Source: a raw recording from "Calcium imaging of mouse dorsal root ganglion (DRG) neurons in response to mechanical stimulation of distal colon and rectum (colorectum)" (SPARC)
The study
Mouse colorectum, spinal nerves and T12 to S1 ganglia are kept alive ex vivo, still connected. The authors apply mechanical and chemical stimuli to the colorectum and film whole ganglia to find which neurons respond and where they lie.

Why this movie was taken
It is one of many recordings made to survey colorectal neurons across ganglia, not chosen for its content. It shows the L1 ganglion of a male mouse, 18.7 weeks, zymosan group (not explained in the record). "Lyr1" may mean a focal layer. VGLUT2 sensory neurons express GCaMP6f (brighter when calcium rises); widefield. From the file name, the stimulus is probably graded distension (15 to 60 mmHg); onset times are not recorded. Top: fluorescence, reduced in size. Bottom: same field, aligned, each spot's rise over baseline relative to its surroundings (black none, white 4%), lightly smoothed; whole-field changes are hidden, and movement, focus shifts or debris can light it up. Rings or crescents are probably dust. 175 frames, one in 12 of 2100, so brief events can be missed; no time stamps (complete recordings last about 30 to 35 s); scale unknown.

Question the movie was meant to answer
Do any neurons in this ganglion change calcium during the recording, and if so which, when and for how long?

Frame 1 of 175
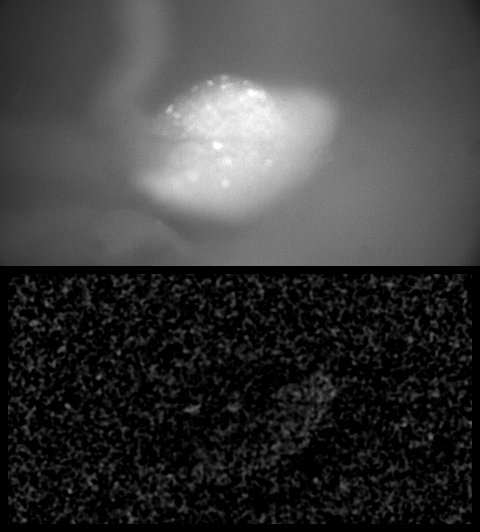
The L1 ganglion houses the cell bodies of sensory neurons, each sending one axon branch to the periphery and another toward the spinal cord. In mice, some thoracolumbar neurons reach the colorectum through the lumbar splanchnic nerves, but they are a small minority among neurons serving skin, muscle and other viscera. When the gut wall stretches, mechanically gated channels in their endings can trigger spikes. Spikes that invade the soma open voltage-gated calcium channels, and GCaMP6f brightens within a fraction of a second, then fades more slowly as calcium is cleared. The probable graded distension therefore asks which few somata are wired to the colorectum and at what load they fire.

For now the ganglion looks quiet. Packed VGLUT2 neurons are resolved mainly on its domed upper part, while the flanks blur out of focus, so deeper cells could respond unseen. A few somata near the dome's edge and mid-ganglion stand out, but steady brightness alone could mean strong GCaMP expression, raised resting calcium or damage. In the rise map, no compact soma-sized signal stands clear of noise; two weak patches mid-ganglion and a diffuse haze along the blurred flank more likely reflect slight movement or focus drift than firing.

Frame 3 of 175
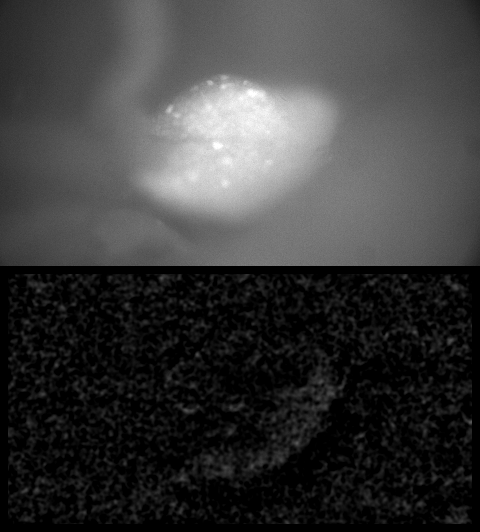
The L1 neurons remain quiet over this interval, which lasts roughly 0.4 s if the recording has the usual length. A spike burst in a colorectal neuron could already have brightened its soma within that time, since GCaMP6f rises in a fraction of a second. Instead, the bright somata at the dome's edge and mid-ganglion hold steady, and no cell-sized rise appears in the map.

The haze now forms a more continuous band along the ganglion's blurred flank, bordered by a darker strip just outside it, while the two mid-ganglion patches have thinned into faint crescents. A band that follows the tissue margin, with gain on one side and none on the other, fits a small shift or tilt of the ganglion better than many neurons firing together, though firing in out-of-focus cells cannot be fully excluded. Either no effective stretch has reached the gut wall yet, or the visible cells do not respond to it.

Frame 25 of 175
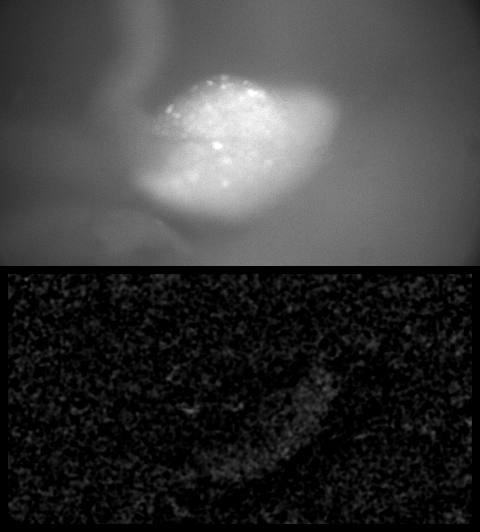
The ganglion's visible neurons stay at resting calcium for about another 4 s, assuming the usual recording length. The bright somata at the dome's edge and mid-ganglion neither brighten nor fade, and no compact, cell-sized rise outlasts the noise. A single brief burst could fall between sampled frames, but sustained firing in an in-focus colorectal neuron should have kept calcium raised across several of them. Steadily bright cells are therefore more likely to differ in GCaMP expression or resting calcium than to be responding to the gut now.

The flank band and the mid-ganglion crescents persist at nearly the same place and strength, without the rise and decay expected of a calcium transient. That fits a small, lasting offset in position or focus from the baseline better than activity, although steady firing in blurred cells is not ruled out. Because stimulus onset is unknown, this silence could precede distension or mean that these cells do not serve the stretched gut.

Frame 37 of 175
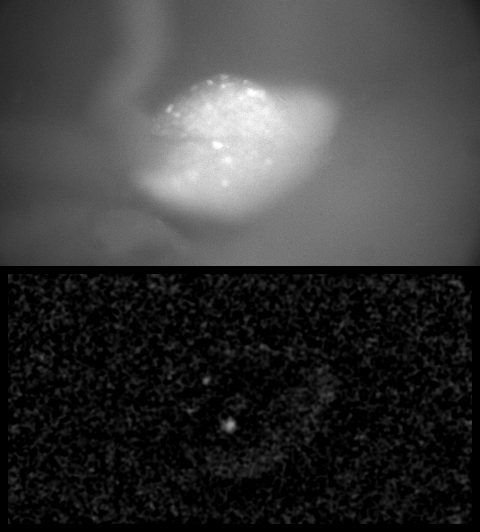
The ganglion's silence ends as one mid-ganglion neuron, just below the brightest soma, raises its calcium. Its compact, soma-sized signal is barely present at frame 34 and clear by 37, about 0.6 s later, and the cell also brightens by roughly 3% in the fluorescence. This probably reflects a spike train invading the soma and opening calcium channels faster than calcium is cleared. From frame 33 the ganglion starts to slide slowly from its starting position, by far less than a soma's width, and the flank band and crescents fade with it. Movement is still a poor explanation for the neuron: its signal is a filled spot, and the brighter neighbour does not light up with it.

A second, smaller spot within the dome appears at frame 27, is lost by 29, and returns at 33 and again at 37. It may be a neuron firing brief, separate bursts. Its first flicker comes before the ganglion moves, so some of its firing is probably spontaneous.

The slide could be the first pull of gut distension passed along the attached nerves, with the mid-ganglion neuron recruited at once. With onset unknown, spontaneous firing or input from another target remains possible. Whether its calcium stays raised will help.

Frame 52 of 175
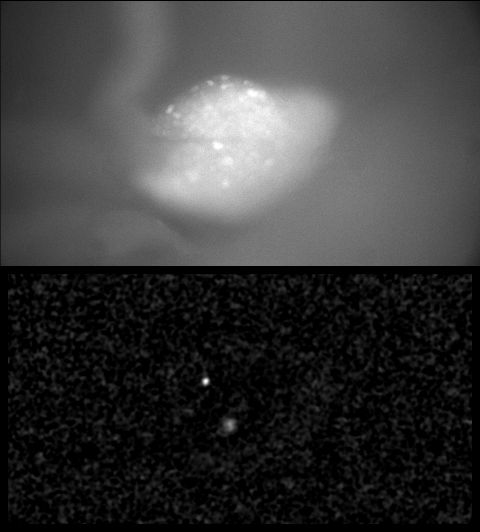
The weak spot within the dome now proves to be a responding neuron. Its calcium climbs steeply from frame 37 to 41 and then stays high, with the soma about 10 to 13% brighter than its surroundings, through 47. It falls to less than half of that by 52, where it still stands near the top of the map's range. Its sharp, fixed outline and orderly rise fit a spike train loading the soma with calcium, and the fall, about 1 s long so far, fits clearance once firing slows.

The mid-ganglion neuron does not hold its calcium. It drops to a faint trace by frames 42 to 45, then recovers by 47 to 49 and remains raised at 52, probably after a second burst about 2 s after the first. One cell dips while the other is high, and the ganglion only creeps slowly in one direction throughout, so movement or a focus change is a poor explanation.

Both cells fire while the ganglion is displaced, as they might if distension drives them; their endings would then differ in threshold, adaptation or local wall strain. Independent spontaneous firing remains possible. Other visible somata show no clear rise.

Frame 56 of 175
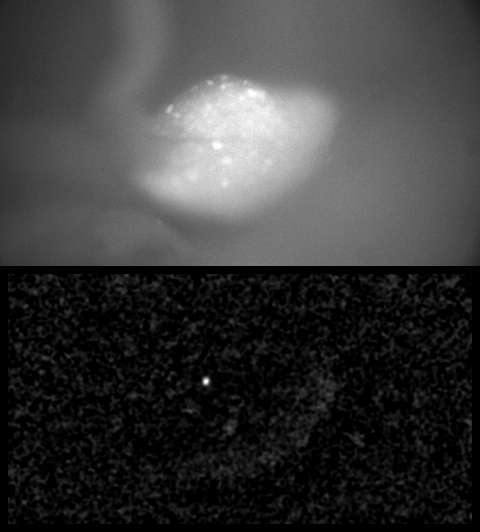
The small neuron within the dome fires again before its calcium has cleared. Its spot dims until frame 53, then brightens at 54 and stays near the top of the map's range to 56. Without new entry its calcium should have kept falling, so a further short burst has probably reloaded the soma; a slowly adapting ending firing unevenly under load, or spontaneous bursting, would do this.

The mid-ganglion neuron moves the opposite way, fading steadily to a faint trace by 56. Its fade begins by frame 52, before anything moves, which fits clearance after its second burst rather than a shift of focus.

At frame 56 the ganglion slips most of the way back to its starting position, and the flank band returns with it. The slow displacement that began at 33 has therefore lasted about 4.6 s, close to the 5 s pressure steps published for this kind of preparation [PMC6513768], so it may mark the first, weakest distension. If so, unloading has just begun, and drive from stretch should now end in both cells. No other soma clearly joins.

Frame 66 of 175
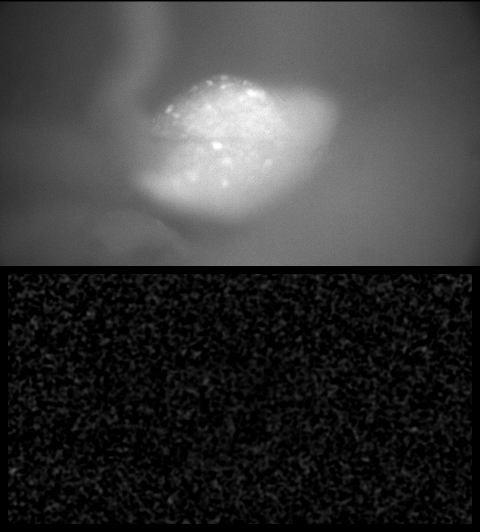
The small neuron within the dome has stopped firing, or nearly so, and is clearing its calcium. Its spot dims in order from frame 56, is clearly weaker by 59, faint by 63 and close to lost by 66, with a time constant of a little over 1 s. Pumps and mitochondria removing calcium would give this, although a tapering spike train would look similar. The decline follows the ganglion's release at 56, as unloading of its ending would predict, but adaptation or the end of a spontaneous burst fits too. Its main response lasted about 5 s, from near frame 38 to 63.

The mid-ganglion neuron rises a third time, weaker, peaking near frame 62 while the ganglion lies still in its released position. Neither movement nor maintained stretch explains that rise. Its three peaks come 2 to 3 s apart, so it probably fires in its own bursting rhythm, whatever started it; by 66 it too has nearly cleared.

At frame 65 the ganglion is pulled away from its starting position again, 32 frames (roughly 6.5 s) after the first shift began. The band and crescents vanish because the tissue passes through the map's average position, not because it has returned to rest. No other visible soma responds.

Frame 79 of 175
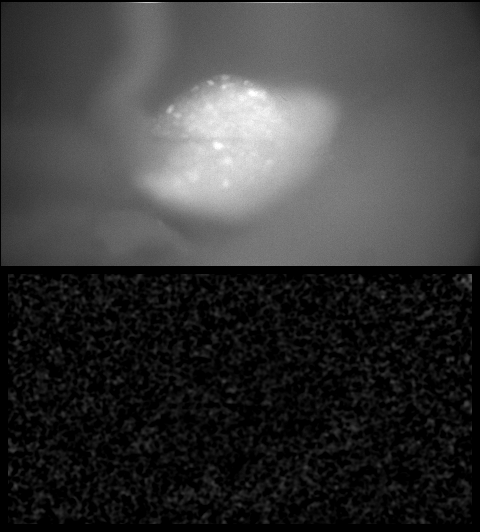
The ganglion is now held in a second displacement, about twice the first, and for about 2.4 s no visible neuron raises its calcium. The shift that began at frame 65 grows until the early 70s and then only creeps. If these holds are rising pressure steps, which the second, larger pull makes more likely, this step should recruit any stretch-sensitive ending that the first one drove.

The small dome neuron does not fire again strongly enough to show. Known low-threshold colorectal neurons answer every pressure step [PMC6513768], so its silence argues against simple coding of wall stretch; an adapted ending or a spontaneous burst that had run its course fits better. Its earlier response ended without a visible afterdischarge.

The mid-ganglion neuron also leaves no trace. Its bursts are not restarted by the larger pull, as expected if its rhythm is intrinsic or comes from elsewhere. The map is nearly even because the ganglion happens to lie close to its average position, so a sustained rise in a focused soma should be easy to see, and none appears.

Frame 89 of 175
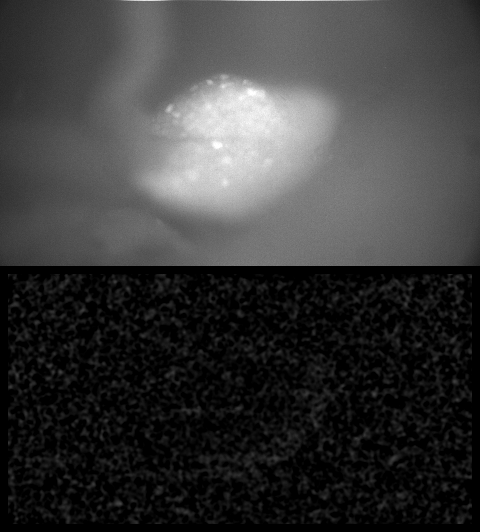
The ganglion's neurons stay silent for about another 2 s, first under the second hold and then as it ends, so the silence since the small dome neuron cleared its calcium now lasts more than 4 s. Neither that neuron nor the mid-ganglion neuron produces a compact rise, and no other visible soma does. If the hold is a pressure step, these cells ignored its whole length; adaptation after the first step, or firing that never depended on distension, would explain this.

At frame 89 the ganglion drops back toward its starting position, about 5 s after it was pulled. A very faint haze just outside the blurred flank through frame 87 gives way to a faint band just inside it at 89. A signal that crosses the margin as the tissue moves is an edge effect, not neurons firing. No soma brightens on release either, so there is no visible off-response.

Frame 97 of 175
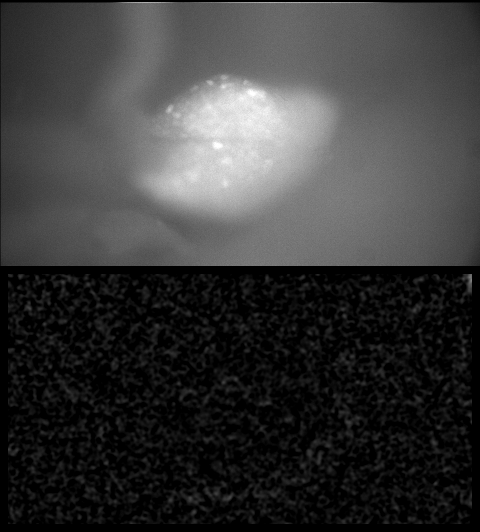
The ganglion's neurons remain at resting calcium for about another 1.6 s, extending the silence since the small dome neuron cleared its calcium to roughly 6 s, longer than its response. That neuron shows no rise here, so any drive it still receives is too weak to load its soma visibly.

The ganglion rests near its starting position from frame 89 to 96, and the flank band returns with it, as it did when the recording opened. At 97 it is pulled away again and the band vanishes. This third pull comes 32 frames after the second, just as the second followed the first, with about 5 s of displacement and 1.6 s of rest in each cycle. Such regular, growing pulls fit a programmed series of pressure steps much better than perfusion or drifting focus, although no pressure signal confirms it.

The mid-ganglion neuron does not return with the band. Position alone therefore does not produce its signal, which strengthens the case that its earlier bursts were real.

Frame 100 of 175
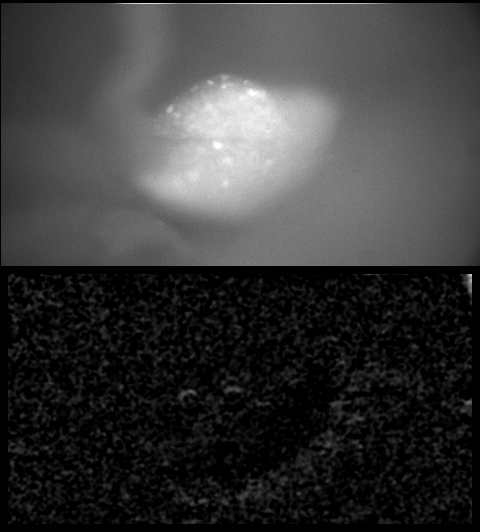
The ganglion's neurons stay at resting calcium for about another 0.6 s as the third pull develops, so the silence since the small dome neuron cleared its calcium reaches roughly 6 to 7 s. Neither that neuron nor any other visible soma produces a filled, cell-sized rise, so no new recruitment can be read here.

By frame 98 the ganglion already lies farther from its starting position than at any point in the second hold, and a faint haze lies just outside the blurred flank, with a darker strip inside it, through 100. This reverses the band seen at rest, as expected once the tissue edge has passed its average position; calcium entry should brighten neurons within the ganglion, not the space beyond it. Two thin crescents return in the same step, probably dust whose position relative to the aligned tissue has changed. If this is a higher pressure step, the first 0.6 s has not driven a visible cell, but the dome neuron's first rise was slower than that.

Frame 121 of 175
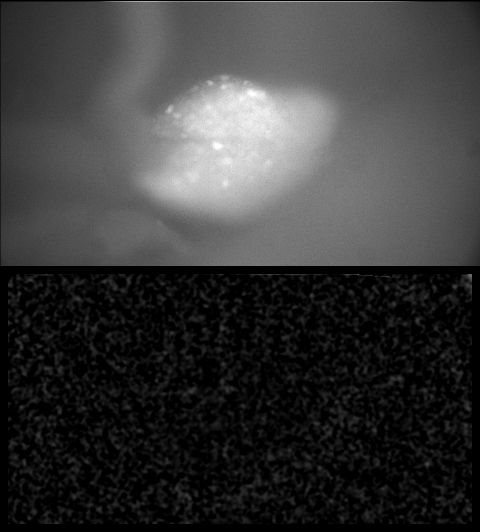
The third pull runs its course without exciting a visible neuron, extending the silence since the small dome neuron cleared its calcium to about 11 s, about twice its response. Neither that neuron nor the mid-ganglion one produces a filled, soma-sized rise, and no other visible soma joins.

The ganglion creeps farther from frame 100 to 120, as loaded tissue does, then drops most of the way back in a single 0.2 s step at 121. The hold lasted about 5 s, like the two before it, and reached about twice the second one's displacement. The haze beyond the flank, the dark strip and the crescents go with it, so they report position, not neurons clearing calcium. The map is now nearly even, so a sustained rise in a focused soma should be easy to see, and none appears.

If these pulls track rising gut pressure, as their length, regularity and growth suggest, the dome neuron was silent at two stronger steps after firing during the weakest. That is hard to reconcile with a threshold for stretch alone and favours adaptation or firing independent of the load.

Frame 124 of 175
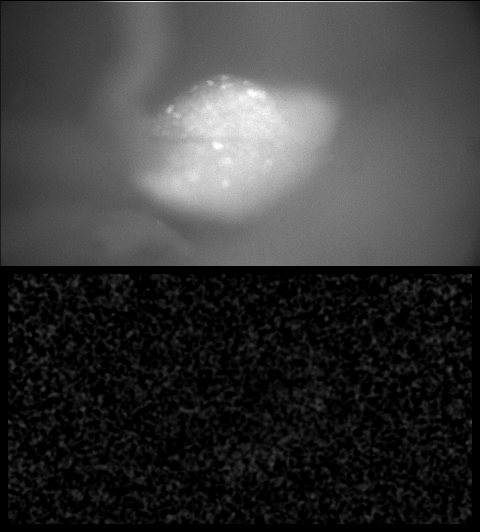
The ganglion's neurons stay at resting calcium for about another 0.6 s, so more than 10 s have now passed without a visible response since the small dome neuron cleared its calcium. GCaMP6f should have recovered long before this, so the dome neuron's silence means that too few spikes are reaching its soma to raise calcium visibly, not that the reporter is still spent. The mid-ganglion neuron also shows no filled, soma-sized rise.

The only organised change is a very faint haze just inside the blurred lower and outer flank from frame 122 to 124, where the band lies whenever the ganglion is near rest. It has no cell-sized core and barely exceeds the noise, so the ganglion has probably just settled close to, but not fully at, its starting position after the release at 121. Weak activity in blurred, deeper neurons cannot be excluded, but nothing here supports a new recruitment.

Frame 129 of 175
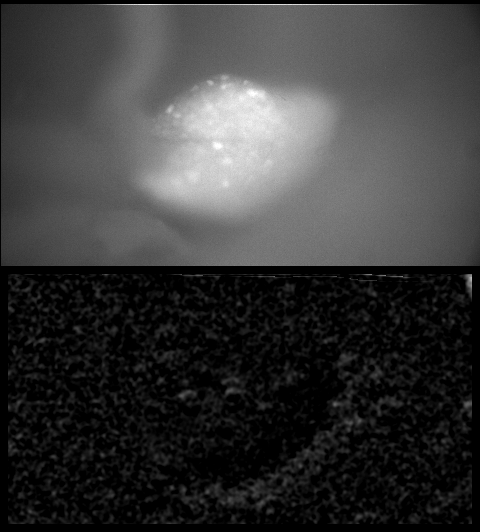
The ganglion's neurons stay at resting calcium for about another 1 s, so roughly 12 to 13 s have passed since the small dome neuron cleared its calcium. Neither that neuron nor the mid-ganglion one shows a filled, soma-sized rise, and no other visible soma joins.

A fourth pull begins at frame 129, exactly 32 frames after the third, and in 0.2 s moves the ganglion about as far as the third hold ever did. The faint band inside the blurred flank, strongest near frame 127, is replaced by haze outside the margin, a broad dark zone within it and two crescents, the pattern of displaced tissue rather than calcium entry. Four equally spaced, growing pulls match the four rising pressure steps used in earlier work on this preparation [PMC6513768], so this is probably the strongest distension. A high-threshold colorectal ending could answer only now; its soma may not yet be visibly loaded, so the next seconds are the useful test.

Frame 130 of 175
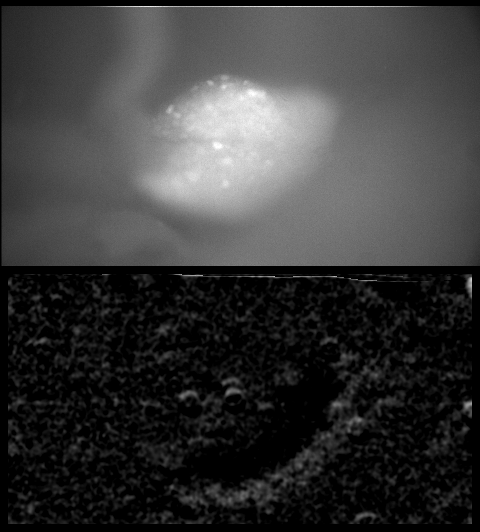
The ganglion is still being displaced, and its neurons have not visibly answered. In about 0.2 s the dark zone inside the blurred flank deepens and the haze beyond the margin strengthens, so the movement that began by frame 129 is continuing rather than springing back. The mid-ganglion crescents sharpen into matching pairs, bright above and dark below, and similar ones appear well outside the ganglion. Signals with the same orientation on and off the tissue cannot be somata loading calcium; they fit fixed dust left behind as the tissue moves. Because the flank pattern survives alignment, the ganglion has probably also tilted or changed focus.

Neither the small dome neuron nor the mid-ganglion one shows a filled, soma-sized rise. If this pull is the strongest distension, as its timing and size suggest, 0.2 s may be too short for spikes to load a soma visibly. The darkened flank could also hide weak responses there, so the test is still open.

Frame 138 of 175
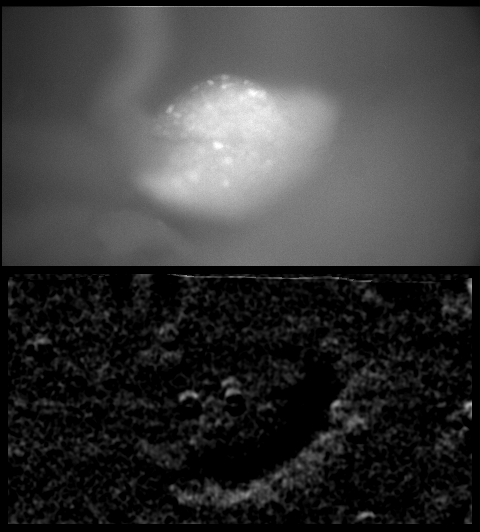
The ganglion is now held in its farthest displacement, and its neurons stay at resting calcium for about another 1.5 s. About 1.8 s after the pull began, neither the small dome neuron nor the mid-ganglion one shows a filled, soma-sized rise that stands clear of noise. The dome neuron's first rise began about 1 s after the first pull, so it is not repeating that timing. If the pull is the strongest pressure step, its ending is adapted, weakly strained or slow to reach threshold; the hold is not over, so a late response remains possible.

The dark zone inside the blurred flank and the haze beyond it persist and slightly strengthen, so the tissue creeps or holds rather than springing back, as loaded tissue would. Faint paired bright and dark strips also appear along the blurred nerve or root beside the dome by 137 to 138, suggesting that it shifts too. The brighter spots at the flank margin lie within the haze, and one forms a crescent, so they are more likely dust or edge effects than responding neurons. Weak firing beneath the darkened flank remains possible.

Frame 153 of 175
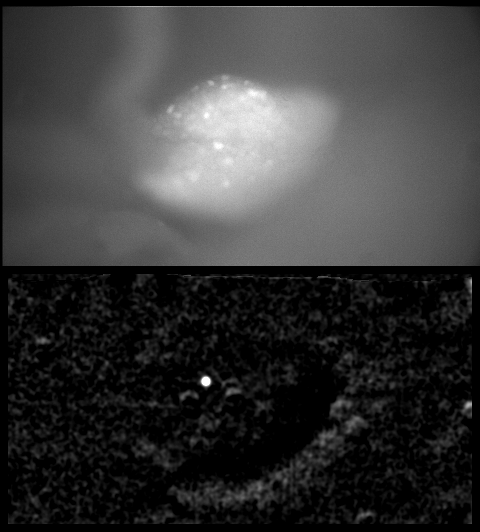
The small dome neuron fires strongly again after roughly 15 s of silence. Its soma shows no rise at frame 141, a compact one at 143, and reaches the map's 4% ceiling by 145, staying there through 153, about 1.6 s. In the fluorescence the soma becomes about 17 to 18% brighter relative to its surroundings, more than in its first burst, and holds that level from 147 to 153. A filled, fixed spot that rises while the tissue is held nearly still fits a spike train loading the soma, and the plateau shows that entry is balancing clearance.

The firing begins about 2.6 s into the fourth and largest pull. If that is the strongest pressure step, an ending that needs high or slowly building wall tension could fire late in it. But a high-threshold ending should not also have fired during the weakest pull, within about 1 s, while ignoring the two between. Spontaneous bursting that happens to overlap two of four pulls therefore remains a serious alternative. The mid-ganglion neuron and other visible somata do not join. At 153 the displacement begins to ease.

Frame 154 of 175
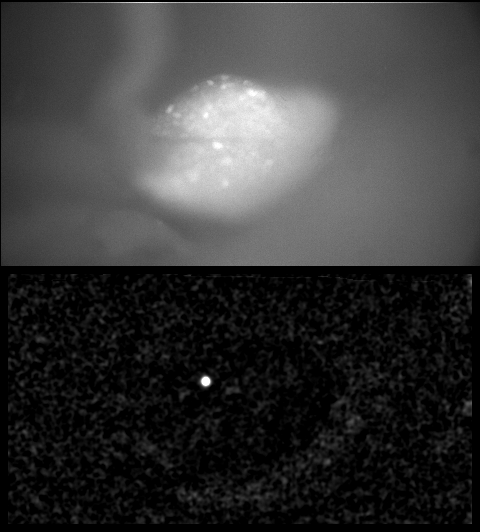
The small dome neuron still holds high calcium while the ganglion is released toward its starting position. In about 0.2 s the haze beyond the blurred flank, the dark zone inside it and the crescents all fade sharply together, yet the neuron's filled spot stays at the map's 4% ceiling with the same outline. That separation strengthens the reading of real calcium entry, because a movement signal should have vanished with the rest of the pattern.

Above the map's ceiling, the soma's fluorescence has dipped from about 18% to 16% over its surroundings, the first drop since the plateau formed. It may mark the start of clearance as the ending is unloaded, but one 0.2 s step during movement is too little to be sure.

The displacement, held since frame 129, lasted about 5 s, like the three before it, which supports a repeated, timed load on the gut. If release unloads the neuron's ending, firing should stop and the soma should dim steadily from now. Continued brightness would instead suggest drive independent of the load. No other visible soma joins.

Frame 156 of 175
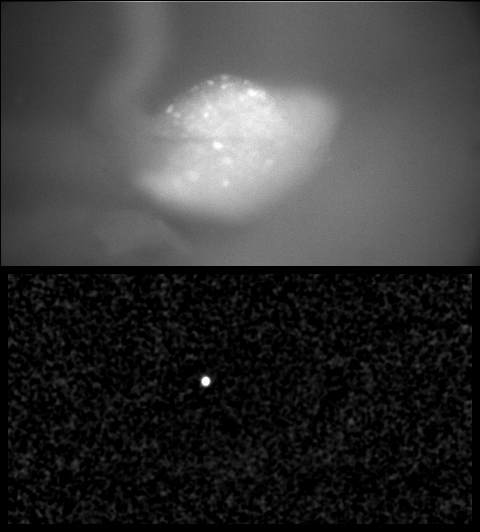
The small dome neuron's calcium is now falling, though it is still high, as the ganglion settles close to its starting position. The haze beyond the blurred flank is almost gone by frame 155 and the map is nearly even at 156, yet the neuron's filled spot stays at the 4% ceiling, so its signal does not depend on the displaced position. Calcium entry is much the best reading.

Beneath that ceiling the soma has dimmed from about 18% to 14% over its surroundings since frame 153, and the spot's saturated core is slightly narrower. Clearance therefore began to exceed entry within a few tenths of a second of release. Unloading of a stretched ending would do this, but a spontaneous burst ending at the same moment cannot be excluded from one coincidence. The fall is gentle, so some spikes may still be arriving. Neither the mid-ganglion neuron nor any other visible soma joins.

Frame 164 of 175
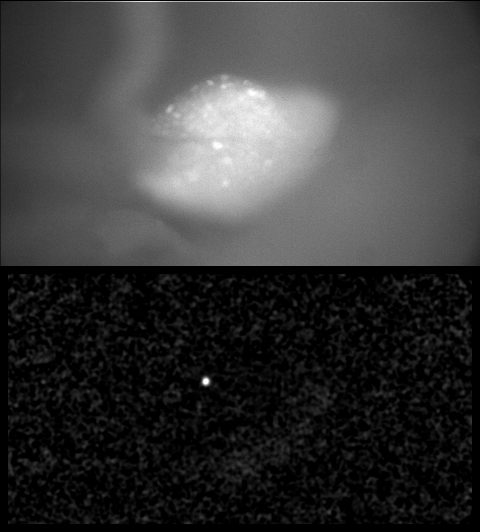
The small dome neuron keeps losing calcium, though it is still well above baseline. Its spot contracts step by step from frame 156 to 164 while its centre stays at or near the 4% ceiling, and the soma's fluorescence falls from about 14% to 8 or 9% over its surroundings. A narrowing saturated core means that the hidden peak is coming down, not that the cell is shrinking. Clearance is therefore outpacing entry, so firing has probably slowed or stopped.

The decline follows the release that began at frame 153, as unloading of its ending would predict, but adaptation or a spontaneous burst running out fits too. About 2 s after release roughly half the signal remains, a slower fall than after the first burst, so some spikes may still be arriving or the larger calcium load may take longer to remove. The response has lasted about 4 s.

A faint haze builds inside the blurred flank, as whenever the ganglion lies near rest. The dome neuron's steady decline does not follow it, and no other visible soma joins.

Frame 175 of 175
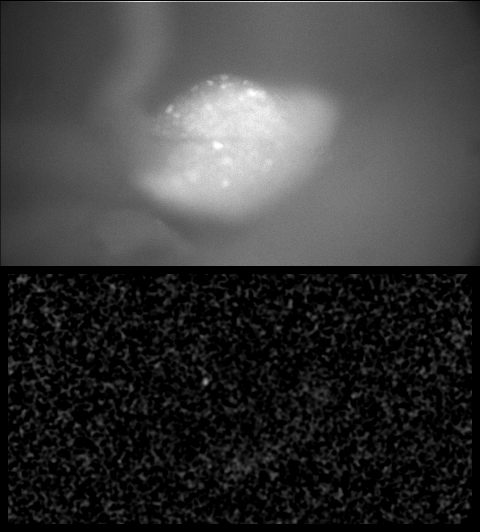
The small dome neuron has cleared most of its calcium, with no sign of renewed firing. Its spot leaves the 4% ceiling near frame 170 and is weak by 175, where about a sixth of the peak fluorescence rise remains. The flank haze largely persists through 173, so movement does not explain the fall. From release at 153 the decline follows one smooth exponential with a time constant of about 2.5 s, twice as slow as after the first burst. A larger calcium load taking longer to remove, or a tail of spikes, could explain this.

The recording thus gives two responders. The dome neuron raised calcium for about 5 s early on and for more than 6 s at the end; the mid-ganglion neuron gave three smaller bursts between frames 34 and 66. Blurred cells are untested. The four regular, growing pulls on the ganglion probably mark graded distension. The dome neuron fired during the first and fourth and dimmed after each was released, but it ignored the second and third and flickered before the first. The mid-ganglion neuron burst on after the first release. Neither therefore follows load simply, and whether distension drove them needs the pressure trace or repeated trials.

